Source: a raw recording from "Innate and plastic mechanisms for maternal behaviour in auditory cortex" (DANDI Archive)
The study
Virgin female mice can learn to retrieve isolated pups, which emit ultrasonic distress calls, while co-housed with a mother and litter. The authors imaged calcium in excitatory or inhibitory neurons of the auditory cortex of female mice while playing pure tones, recorded pup calls, or calls morphed to be faster or slower, to ask how much of the cortex's sensitivity to pup calls is innate and how experience and oxytocin shape it.

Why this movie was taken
It is one of the pure-tone recordings. Mouse EV27 (C57BL/6) is a pup-experienced, co-housed virgin; left auditory cortex is imaged in vivo by two-photon microscopy. A calcium indicator (type not recorded) in excitatory neurons brightens as calcium rises with firing. Tones in half-octave steps were played, but sound times are not stored, so brightening cannot be matched to a tone. One grey panel; scale not recorded; orientation may be rotated or mirrored. Excerpt of raw frames 666-899 of 1450, at 3.9 frames per second, about 59 s; clip time starts at 0. Running mean of 3 frames (0.8 s), light smoothing, fixed contrast, gamma 0.7, enlarged 1.5-fold. Motion and bleaching are not corrected, so shifts of the tissue or focus can also change brightness.

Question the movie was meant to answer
Which excitatory neurons, if any, change in calcium signal while pure tones are played, and when and how strongly?

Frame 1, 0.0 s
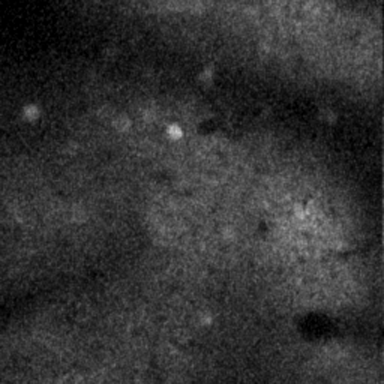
Excitatory neurons of the left auditory cortex, probably in the upper layers usually reached by two-photon imaging, sit here in a mesh of dendrites and axons (neuropil). In auditory cortex generally, tone-driven input from the thalamus and from neighbouring cortical cells depolarises these neurons. Spikes open voltage-gated calcium channels, and the indicator brightens within a fraction of a second, then fades over roughly a second as calcium is cleared. Inhibition keeps firing sparse, and each cell usually prefers certain frequencies, so a given tone should recruit only a few cells. The recording asks which cells those are in a virgin female experienced with pups.

At this moment most of the population appears quiet: only a few compact cell bodies stand out from the diffuse neuropil glow, one strongly and another, farther out, more weakly. Either could be firing, but a steadily high indicator level or resting calcium would look the same in one frame; later fading would favour activity. The neuropil is uneven, brightest around a small cluster of cell-like profiles, perhaps reflecting expression or depth. The dark oval and broad dark bands are probably blood vessels, which lack indicator and shadow the tissue beneath them.

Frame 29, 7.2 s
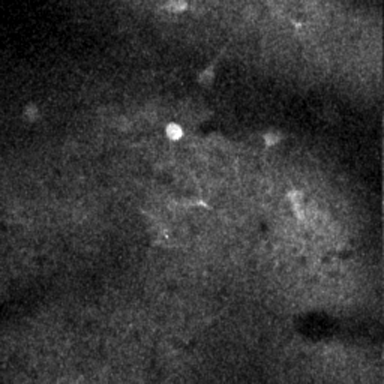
Excitatory neurons become active one after another rather than all at once, probably as a tone or ongoing cortical activity drives different cells to fire. A neuron at the tissue edge beyond the broad dark band rises first, from about 3.3 s, peaks at 4–5 s and is already fading when the others begin. From about 5.9 s a triangular cell body with a thin process at its apex lights up severalfold in the bright cluster, and a neuron bordering the dark band emerges from near invisibility. A fainter cell within the band follows, with a thin process. The persistently bright cell rises most steeply from about 6.5 s, to nearly twice its earlier level, which supports real activity on top of a high baseline. The elongated cell touching the triangular one changes little over these last seconds, and the outlying weaker cell fluctuates and ends dimmer.

Thin processes also light up: one long stretch peaks at 5.9 s, before the bright cell, and is nearly gone by 7.2 s, when a different short segment glows. These are probably dendrites or axons carrying brief calcium rises, perhaps from backpropagating spikes or local input. The vessels stay in place and cells change differently, which argues against sideways motion, but a small focus shift could still reveal some processes.

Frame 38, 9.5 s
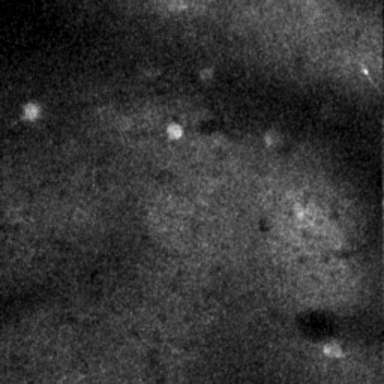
Activity passes from one small group of excitatory neurons to another. Most cells that were active at 7.2 s fade over about two seconds: the bright neuron, the one bordering the dark band and the triangular cell in the cluster, while the neuron at the tissue edge continues a decline begun near 5 s. Their firing has probably slowed, letting pumps and exchangers clear calcium; the bright neuron's fall strengthens the case that its earlier rise was activity.

Meanwhile, a neuron beside the oval vessel emerges by 7.7 s, reaches a plateau by about 8.2 s and holds it. The outlying neuron, dim before, rises quickly from about 8.2 s, peaks near 8.7–9.0 s with a short process visible, then begins to fade. This staggered recruitment could reflect different tone preferences or ongoing cortical activity.

The central process dims, while a bright spot with a thin process appears beyond the dark band by 9.2 s, perhaps local dendritic or axonal calcium. A slight focus change could contribute to these fine processes, but less easily explains the somata's opposite, staggered changes.

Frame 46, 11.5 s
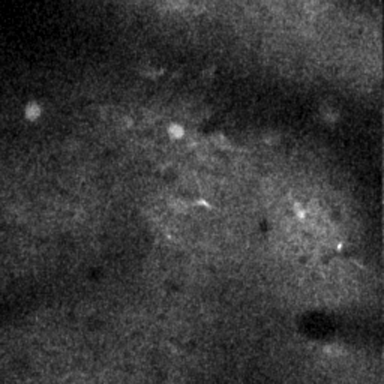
The recently active excitatory neurons quieten while calcium signals appear in thin processes and a few other cells. The neuron beside the oval vessel holds its signal until about 10.3 s, then falls to half by 11.5 s; the one bordering the dark band fades more gradually, and the outlying neuron also dims, consistent with calcium clearance after firing slows. In the cluster the elongated cell begins to brighten from about 10.8 s while its triangular neighbour, active near 6.5 s, stays dark, so this is probably a different cell starting to fire. A faint cell also emerges within the dark band.

A short process beside the persistently bright neuron glows at 10.2 s, and segments farther along strengthen as it fades. A central process follows from 10.8 s, and a bright spot at the cluster's edge by 11.5 s. These are probably dendrites or axons with local calcium rises. However, the cells and vessels shift slightly, small dark gaps change shape, and the outlying neuron loses its attached process, so a focus change probably contributes.

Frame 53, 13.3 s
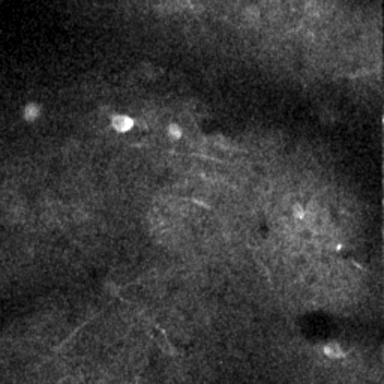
Another excitatory neuron, between the outlying cell and the persistently bright one, probably fires a strong burst. It is barely distinguishable until 12.0 s, appears at 12.3 s with a slightly dim centre, as when indicator is excluded from the nucleus, and is the brightest soma by 12.8 s. Its signal stays high to 13.3 s, as spikes keep adding calcium or the indicator releases it slowly. The elongated cell in the cluster peaks near 12.3 s and then declines. The neuron beside the oval vessel rises again from 12.8 s, its second event, so it may be driven repeatedly. The persistently bright neuron barely changes, and the faint cell in the dark band is nearly lost.

The spot and thin process at the cluster's edge strengthen until about 12.3 s, then fade. From 13.1 s, far from the cluster, two long diverging processes light up and converge on a faint cell body that brightens with them. They are probably that neuron's dendrites, invaded by backpropagating spikes. The central process changes shape and a small dark gap shrinks, so a slight focus shift may help reveal these processes, but less easily explains a soma and its dendrites appearing together.

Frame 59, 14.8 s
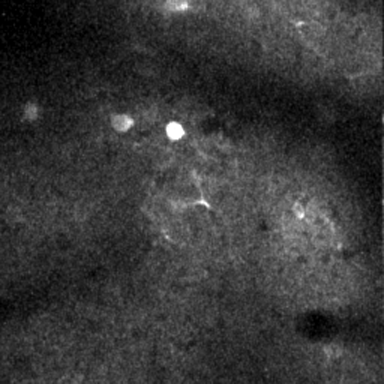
A second group of excitatory neurons fires as the previous one quietens. The neuron that burst at 12.3 s and the one beside the oval vessel fade over about 1.5 s, as calcium is cleared after firing slows. From 14.3 s the persistently bright neuron rises steeply, reaching the display limit by 14.8 s, so its true peak is hidden. The neuron at the tissue edge beyond the dark band and the elongated cell in the cluster strengthen with it. Those two also rose near 3.8 s, the elongated cell only modestly and without the bright neuron, so shared input from a tone or ongoing activity is possible but weakly supported.

The long process beside the bright neuron, seen at 5.9 s, peaks again at 13.8 s and fades as that soma rises, the same order as before. The central process brightens with the soma and reveals a branch point, suggesting a dendrite with calcium entering several branches; its parent cell is not identifiable. The distant diverging dendrites vanish by 13.8–14.1 s while their faint soma outlasts them, as expected because dendritic calcium signals decay faster than somatic ones (shown in visual cortex, PMC6974354). Small dark gaps change, so focus shift may also contribute.

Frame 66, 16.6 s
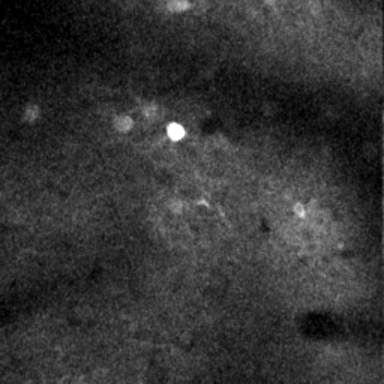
The persistently bright neuron keeps a high calcium load while most of its recent companions quieten. Its soma stays at the display limit throughout, so it probably kept firing, although slow indicator decay from a large burst could also hold it there and hide a partial decline. The neuron at the tissue edge dims by 16.6 s, and the elongated cell weakens more modestly. Shared input may therefore have started these responses together, but firing or calcium clearance then differed between the cells.

The neuron that burst at 12.3 s fades further, while a cell not clearly seen before, lying between it and the bright neuron and bordering the dark band, strengthens from about 15.4 s. The branched central process dims steadily, loses its upper arm by 16.6 s and shows a fainter segment farther along. Calcium clearance may contribute, but a small dark gap changes shape and the 12.3 s neuron looks rounder, so a focus shift probably explains some of this.

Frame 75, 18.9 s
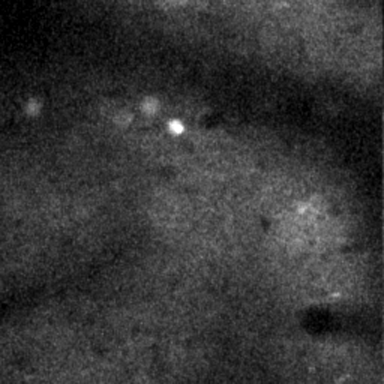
The excitatory population quietens overall, and calcium is probably being cleared from the persistently bright neuron as its firing slows. Its core stays at the display limit, but the saturated area shrinks from about 17.4 s and is clearly smaller by 18.9 s, so the earlier plateau is ending. The neuron at the tissue edge, the elongated profile in the cluster and the neuron that burst at 12.3 s also dim. The cell bordering the dark band instead becomes more distinct and stays visible, which could mean modest continued firing.

The branched central process is nearly gone by 17.9 s. A short curved process then glows beneath the bright neuron at 17.9–18.2 s and fades by 18.4 s, and a small spot appears beside the oval vessel by 18.9 s. These may be brief calcium rises in dendrites or axons. However, cells and vessels drift slightly together and fine neuropil detail is lost, so a focus change probably contributes, perhaps even to the somata's fading and the border cell's gain.

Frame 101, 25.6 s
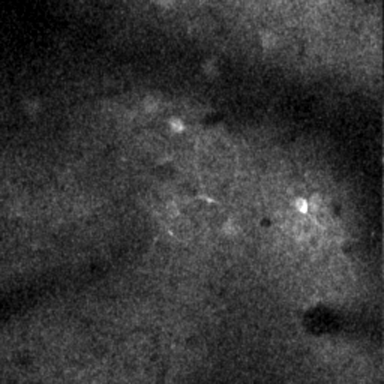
The persistently bright neuron returns toward its earlier level as firing slows and calcium is cleared. Most of its fall comes by 20.0 s, with a brief partial rebound near 20.7 s before it settles. Cells and vessels have slid together by about a third of a cell body since about 17 s and the neuropil texture has changed, so a moved optical section probably contributes. The outlying cell fades gradually, while the cell bordering the dark band holds its signal until about 22.3 s before weakening.

Other excitatory neurons then become active. A cell within the dark band, the one with a thin process near 7 s, returns by 21.8 s with that process visible and again at 23.3 s. At 23.3 s a central cell appears as a ring, as expected when indicator is excluded from the nucleus, with a thin process running toward the bright neuron, probably its dendrite; both are much fainter by 24.6 s. The short process beside the bright neuron also flashes at 23.0–23.8 s, while that soma stays steady. The elongated cell in the cluster rises near 21.5 s, 23.8 s and most strongly by 25.6 s, each time without a clear rise of the bright neuron, which weakens the idea that they always share input.

A central process also glows at 25.6 s; a focus shift may help reveal these fine processes.

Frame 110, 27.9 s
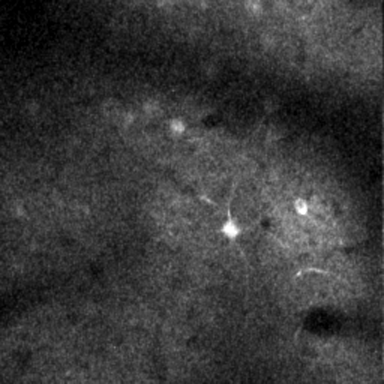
A central excitatory neuron probably fires a strong burst. Its soma is faint at 25.6 s, brightens from 26.1 s and reaches the display limit by about 27.1 s, where it stays. Several dendrites emerge from it in parallel and are clearest at 27.1 s, consistent with spikes travelling back into them and opening calcium channels. The longer processes reaching toward the cluster, and the beaded segment beside the small dark gap, follow the same time course, so some may belong to this cell, though only some visibly connect to it.

By 27.9 s these processes have largely faded while the soma remains bright. Thin dendrites can clear calcium faster because they have more membrane per volume, but a focus shift may contribute, since the dark gap also changes.

The elongated profile dims until 27.1 s, then partly recovers with a ring-like outline, while the persistently bright neuron barely changes. A curved process near the oval vessel strengthens by 27.6 s, later than the central neuron's dendrites, suggesting separate activity or a new focal plane.

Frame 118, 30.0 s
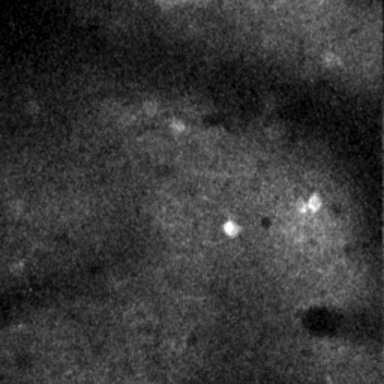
A neighbour of the elongated cell joins the active population, probably by firing a burst. It is barely separable from the neuropil at 28.2 s, emerges from 28.7 s, forms a clear ring by 28.9–29.2 s and is bright by 29.7 s, with its centre partly filled in. The elongated cell, now clearly a separate soma, fades as this one rises, so the two touching cells do not simply share the same drive.

The central neuron dims by 28.7–28.9 s as calcium is cleared, then its soma recovers by 29.7 s, probably from renewed firing. Its dendrites do not return, its outline becomes rounder and the nearby dark gap sharpens, so a focus shift probably hides the dendrites and may contribute to the soma's recovery.

The curved process near the oval vessel also fades by 29.7 s. A faint cell beyond the dark band appears from about 28.7 s, perhaps modestly active.

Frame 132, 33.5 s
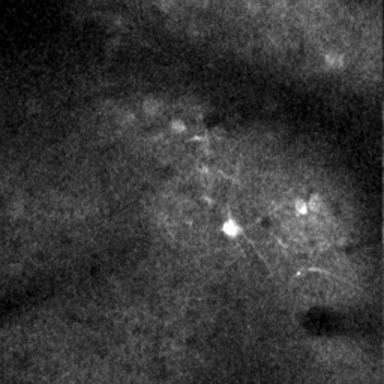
The central excitatory neuron probably fires a second strong burst. Its calcium signal falls until about 31.2–31.7 s, rises clearly by 33.0 s and reaches the display limit by 33.5 s. One attached process brightens by 33.0 s, while the nearby dark gap is still sharp, which favours spikes invading a dendrite over refocusing alone. By 33.5 s more processes glow on both sides of the soma, much as during the burst near 27 s. The gap has now blurred, so a focus shift may help reveal these.

The two touching neurons change places again: the ringed neighbour fades from its burst while the elongated cell recovers by 33.0–33.5 s, supporting separate drive. The neuron bordering the dark band, active near 7 s, shows only a brief, weak ring near 31.2 s, and another faint cell appears within the band.

The curved process near the oval vessel returns by 30.7 s, wavers, and becomes strongest at 33.5 s as the central neuron bursts. Its earlier rise without that soma suggests partly separate input, although its timing near both bursts leaves a link possible. A short process beside the persistently bright neuron flashes at 32.3–32.8 s while that soma barely changes, so it probably reports separate dendritic or axonal activity. A neuron beyond the dark band reappears by 33.5 s.

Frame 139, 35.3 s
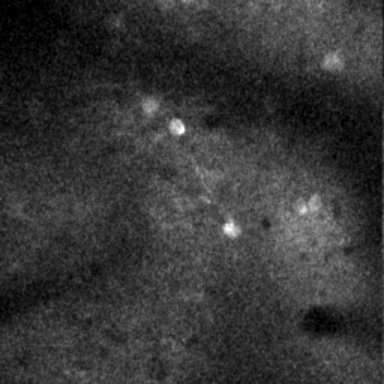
The central excitatory neuron comes out of its second burst, with calcium clearing as firing slows: its soma holds near the display limit until about 34.3 s, then shrinks and dims by 35.3 s. Its dendrites do not fade together. The long processes on the cluster side are lost by about 34.3 s, while a short segment on the opposite side strengthens, joins the soma by 34.3–34.8 s and continues as a thin line toward the dark band before fading. The dark gap sharpens over this period, so a focus shift probably swaps one dendrite for another as calcium falls. The curved process near the oval vessel disappears too.

Near the dark band, a neuron, probably the persistently bright one, rises quickly from 35.1 s, while its neighbour strengthens gradually from 33.8 s. The first rise suggests renewed firing; the second could partly be refocusing, since both somata also become rounder. The elongated profile dims, leaving it close to its touching neighbour, and the neuron beyond the band stays visible.

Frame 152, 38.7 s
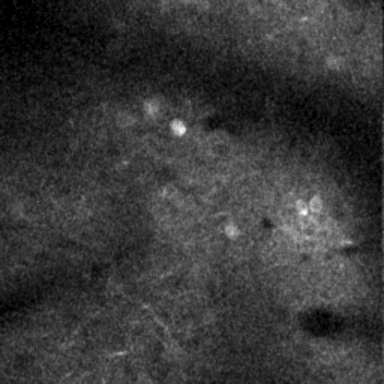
The persistently bright neuron completes another calcium event as the central neuron recovers from its burst. The bright neuron peaks around 35.8–36.4 s, then declines slowly and is still well lit at 38.7 s, so firing has probably slowed but not necessarily stopped. The central neuron loses most of its excess signal by 36.9 s and then changes little, as expected once calcium is mostly cleared. The thin line running from it toward the bright neuron persists to 35.8 s and is lost by 36.4 s, fading with the central soma while the bright one peaks, which supports its being the central cell's dendrite. The neuron beyond the dark band also dims.

Of the two touching neurons, the one nearer the central cell fades into the neuropil by about 37 s, then reappears sharply at 38.7 s, perhaps from renewed firing. Both now look ring-like and the surrounding neuropil gains texture, so a focus shift may contribute. Far away, the long diverging processes seen at 13.3 s light up again at 38.7 s, converging on the same faint soma. Their return in the same branching pattern supports one neuron's dendrites being reactivated.

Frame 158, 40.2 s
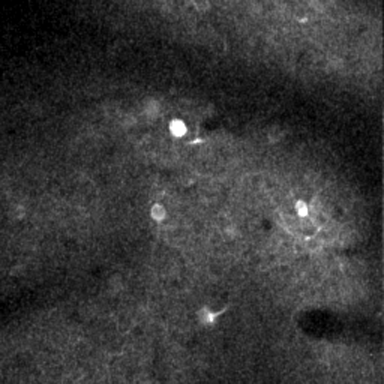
Several excitatory neurons become active in staggered order, probably as each fires its own burst. Of the two touching neurons, the one nearer the central cell rises first and partly reaches the display limit from about 39.2 s, while its partner fades slowly, again arguing against shared drive. Curved processes around it emerge at 39.2–39.4 s and persist, perhaps its dendrites carrying calcium. A neuron between the central cell and the oval vessel, but farther from the cluster, appears faintly at 38.9 s, is bright by 39.4 s and holds its signal with a short, thick dendrite attached.

The persistently bright neuron rises only from 39.7 s, and the short process beside it brightens in parallel. That process flashed alone at 23.3 s and 32.3 s, so coincidence does not show it belongs to this cell. A ring-shaped neuron then emerges from 39.9 s with a thin process, while two nearby spots fade.

The central neuron dims further. The distant diverging dendrites are clearest at 38.9–39.2 s and gone by about 39.9 s, while their faint soma is still visible. That order fits a brief burst, with thin branches clearing calcium first, although a small focus shift could add to the loss.

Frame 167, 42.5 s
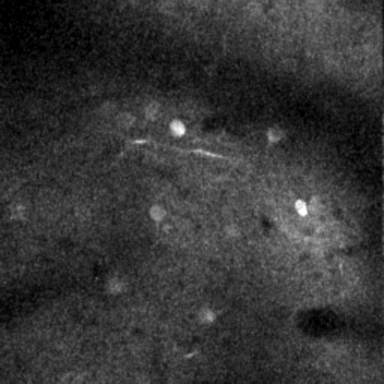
The cells that fired around 40 s quieten while another neuron becomes active. The ring-shaped neuron peaks near 40.5 s with its thin process visible, then fades over about two seconds, and the neuron with the thick dendrite dims from 41.0 s, as expected when firing slows and calcium is cleared. The persistently bright neuron declines slowly; the bright one of the two touching cells stays lit although its curved processes vanish by 41.5 s.

By 41.0 s the distant faint neuron fires again, now more strongly: its soma and the same two diverging dendrites seen at 13.3 s and 39 s brighten together. The dendrites largely fade by 42.0 s while the soma outlasts them, as in visual cortex, where dendritic calcium decays faster than somatic (PMC6974354). The neuron bordering the dark band, active near 7 s, strengthens from about 40.7 s and holds.

The long process seen at 5.9 s and 13.8 s lights up from 42.0 s as the bright neuron dims, so it probably belongs to another cell. The ring now looks filled and faint neighbours sharpen, so a focus shift may contribute.

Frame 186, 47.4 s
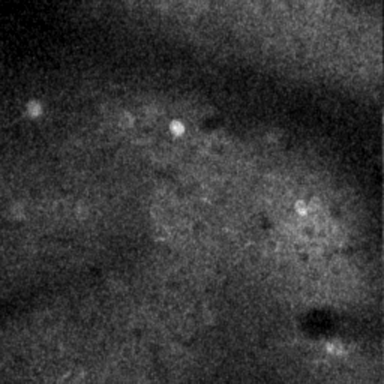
The excitatory neurons that fired around 40–42 s return toward rest as two others become active. The cell bordering the dark band and the scattered neurons far from the cluster fade over about 1.5–3 s, consistent with calcium clearance. The bright one of the two touching cells drops below the display limit and becomes a dim ring by about 45 s, its nucleus probably again visible as an indicator-poor centre. The persistently bright neuron declines slightly and stays well lit, consistent with its high baseline.

The neuron beside the oval vessel, probably the one active earlier, shows two events: it emerges by 44.0 s, peaks near 44.7 s, dips by 45.7 s and peaks higher near 46.6 s. The outlying neuron, strongly active near 8.7 s and invisible just before, also returns by 45.8 s, peaks near 46.6 s and starts to dim. The shared peak hints at common input, but one coincidence is weak evidence.

The long process nearly vanishes by 44.0 s, returns at 45.1 s along the same path and is gone by 46.6 s. Its two segments recover together while the bright soma does not rise, supporting one dendrite or axon of another cell, perhaps reactivated, though a focus shift could also restore it.

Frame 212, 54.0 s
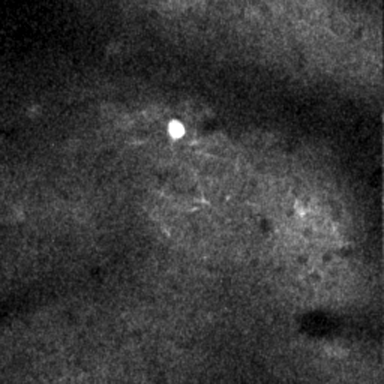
The persistently bright neuron fires strongly twice. It rises abruptly from 48.6 s to the display limit by about 49.2 s, falls back over the next two seconds to its moderate level, and reaches the limit again by 54.0 s. The long process beside it peaks at 48.1 s, about a second before the first somatic peak, an order also seen near 6–7 s and 14 s. It has also lit up alone, so it may be another cell's process that sometimes receives related input.

Branched central processes appear with the second rise, a pairing also seen near 14.8 s, but the first rise comes without them, and one central segment glows at 50.7–51.7 s as the soma declines. They may therefore belong to other cells. Fine processes emerge widely at 54.0 s, so a focus shift may contribute.

The outlying neuron fades over several seconds, consistent with calcium clearance. The tissue-edge neuron brightens near 50.2 s. The neuron beside the oval vessel dims, then recovers from 52.0 s and peaks near 52.5 s, probably from renewed firing, as a cell within the dark band lights up. Beside the small dark gap, a triangular spot with a thin process flares at 50.2–50.7 s and is gone by 53.0 s. This is probably a dendritic branch point or the tip of a soma, with the adjacent diffuse glow perhaps an out-of-focus cell body.

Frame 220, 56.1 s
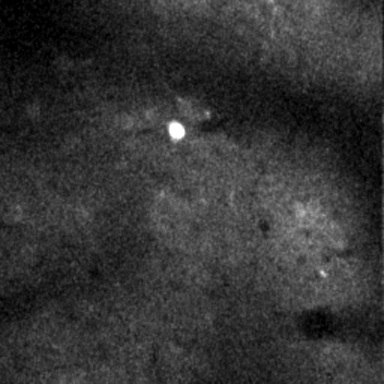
The persistently bright neuron holds a high calcium load while a brief wave of dendritic or axonal calcium passes through the neuropil around it. Its soma stays at the display limit, so continued firing cannot be separated from slow indicator decay. The branched central processes and the segment beside the soma strengthen by 54.3–54.8 s, then fade and are nearly lost by 56.1 s. A triangular branch point farther along peaks slightly later, near 54.8 s, and is still distinct at 55.3 s, so these processes probably do not all follow one calcium time course.

As near 14.8–16.6 s, the central processes fade while this soma stays bright. That repeat would fit recurring shared input, or faster clearance in the neuron's own thin dendrites. However, the same soma reached the limit near 49 s without these processes lighting up, the branch point glowed at 39 s before the soma's rise, and no clear connection is visible, so they more likely belong to other cells or lie at a slightly different depth.

The elongated cell weakens by 56.1 s, while small spots appear at the dark band's edge and between the cluster and oval vessel. Fine neuropil texture and small dark gaps also fade, so a focus shift probably contributes to both losses and gains.

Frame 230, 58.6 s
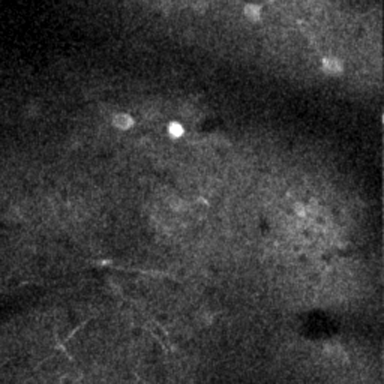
A new group of excitatory neurons becomes active beyond and beside the dark band, probably each firing a burst, as the persistently bright neuron begins to come down. One neuron beyond the band, active near 33.8 s, emerges by 57.9 s and strengthens. Another beyond the band and a ring-shaped neuron beside the bright cell, in the place of the one that burst at 12.3 s, appear abruptly between 58.1 and 58.6 s. These near-simultaneous rises suggest shared drive, from a tone or ongoing activity. The bright soma stays at the display limit, but its saturated area is smaller by 58.6 s, consistent with slowing firing and calcium clearance.

A short central process glows from about 57.3 s without a matching soma. Far from the cluster, a spot appears by 57.9 s and gains a long thin process. Below it the distant neuron lights its diverging dendrites for a fourth time by 58.6 s, as its soma begins to brighten, so it probably joins the same volley. Small dark gaps in the cluster sharpen from 57.9 s, so a focus shift may help reveal some of these structures.

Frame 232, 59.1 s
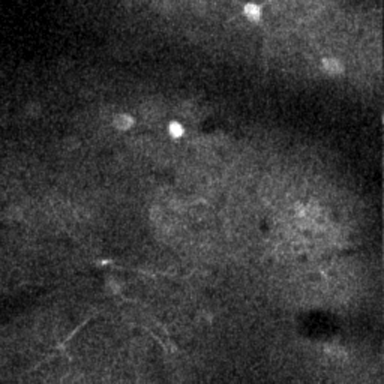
One of the two excitatory neurons beyond the dark band is probably still firing strongly, while the other cells that appeared with it level off or dim. Its soma brightens steadily from 58.6 to 59.1 s, more than doubling, and approaches the display limit, and thin processes emerge on both sides. These are probably its dendrites, with back-propagating spikes opening calcium channels. The other neuron beyond the band dims slightly. The ring-shaped neuron strengthens briefly near 58.9 s, then falls back and loses its sharp outline. Any shared drive at 58.6 s therefore did not sustain equal firing in all three. The persistently bright neuron stays at the display limit, though its saturated area continues to shrink, consistent with calcium clearance.

The distant neuron's soma keeps brightening while its diverging dendrites stay lit, as expected when spikes load thin dendrites first and the cell body follows. The bright spot beside it persists while its long process becomes fainter and beaded, and a small spot appears between the cluster and the oval vessel. The dark gaps in the cluster blur again, so a focus shift may explain some fine changes and perhaps the ring's loss of outline, but less easily the large somatic rise.

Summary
Excitatory neurons of auditory cortex fire sparsely; in awake rats, sounds drive strong firing in fewer than 5% of cells at any instant (PMC2214813). Synaptic drive triggers spikes, calcium enters the soma and dendrites, and the indicator brightens, then fades as calcium is cleared. In this movie small, changing groups became active, usually over a few seconds, against mostly quiet neuropil. The persistently bright neuron kept a raised baseline and rose repeatedly, near 7 s, 14.8 s, 36 s, 40 s, 49 s and from 54 s. A central neuron probably burst near 27 s and 33.5 s, with dendrites lighting up. A distant neuron lit the same diverging dendrites at 13.3 s, 39 s, 41 s and 58.6 s. The outlying neuron was active near 8.7 s and 46.6 s, others peaked near 12.8 s, 40 s and 46.6 s, and a group beyond and beside the dark band appeared at 58–59 s, including probably the 12.3 s neuron again. The tissue slid by about a third of a cell body at 17–20 s and changed texture, then returned gradually by about 45 s, so the cells best seen in between partly reflect a different optical section.

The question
This movie answers it partly. About twenty cell bodies changed. The strongest were the persistently bright neuron (14.8, 49.2 and 54–59 s), the central neuron (27 and 33.5 s), the touching pair (30.0 s for one, 39–43 s for the other), the 12.3 s neuron and one beyond the dark band (59.1 s). Rises took about 0.5–1.5 s, and decay lasted from about 1.5 s to several seconds. Strength can only be ranked roughly, because several cells reached the display limit and motion was uncorrected. Without sound times, no change can be assigned to a tone, so evoked and spontaneous activity, frequency preference and any effect of pup experience remain unresolved.

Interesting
1. Two touching neurons changed in opposite directions at 28–33 s and near 39 s, which could mean different tuning or inhibition of one while the other fires. They are clearly separate cells, but one had a single large event and the opposition does not hold over the whole clip, so confidence in any interaction is low. Test: motion-correct, separate their signals, align to tones, and silence local interneurons.

2. The persistently bright neuron has a high baseline and repeated long events. It may fire unusually often, or carry excess indicator or an altered calcium load. Confidence is high for the pattern, low for its cause. Test: targeted recording of its spikes, and a calcium-insensitive second fluorophore to measure expression.

3. Some thin processes flashed again and again along the same path without a consistent somatic partner: the long process near 5.9, 13.8, 42.5, 45, 48 and 54 s, and the segment beside the bright neuron near 10, 23.5 and 32.5 s. The long process led the bright neuron's rise by up to about a second near 6, 14 and 48 s but not at 42 or 45 s. They could carry local dendritic events, belong to cells outside the plane, or share some input with that neuron. Confidence is low, because focus shifts can mimic this. In contrast, the distant neuron's dendrites lit with its soma each time. Test: fast multi-plane imaging of sparsely labelled neurons with a structural marker, during timed tones.

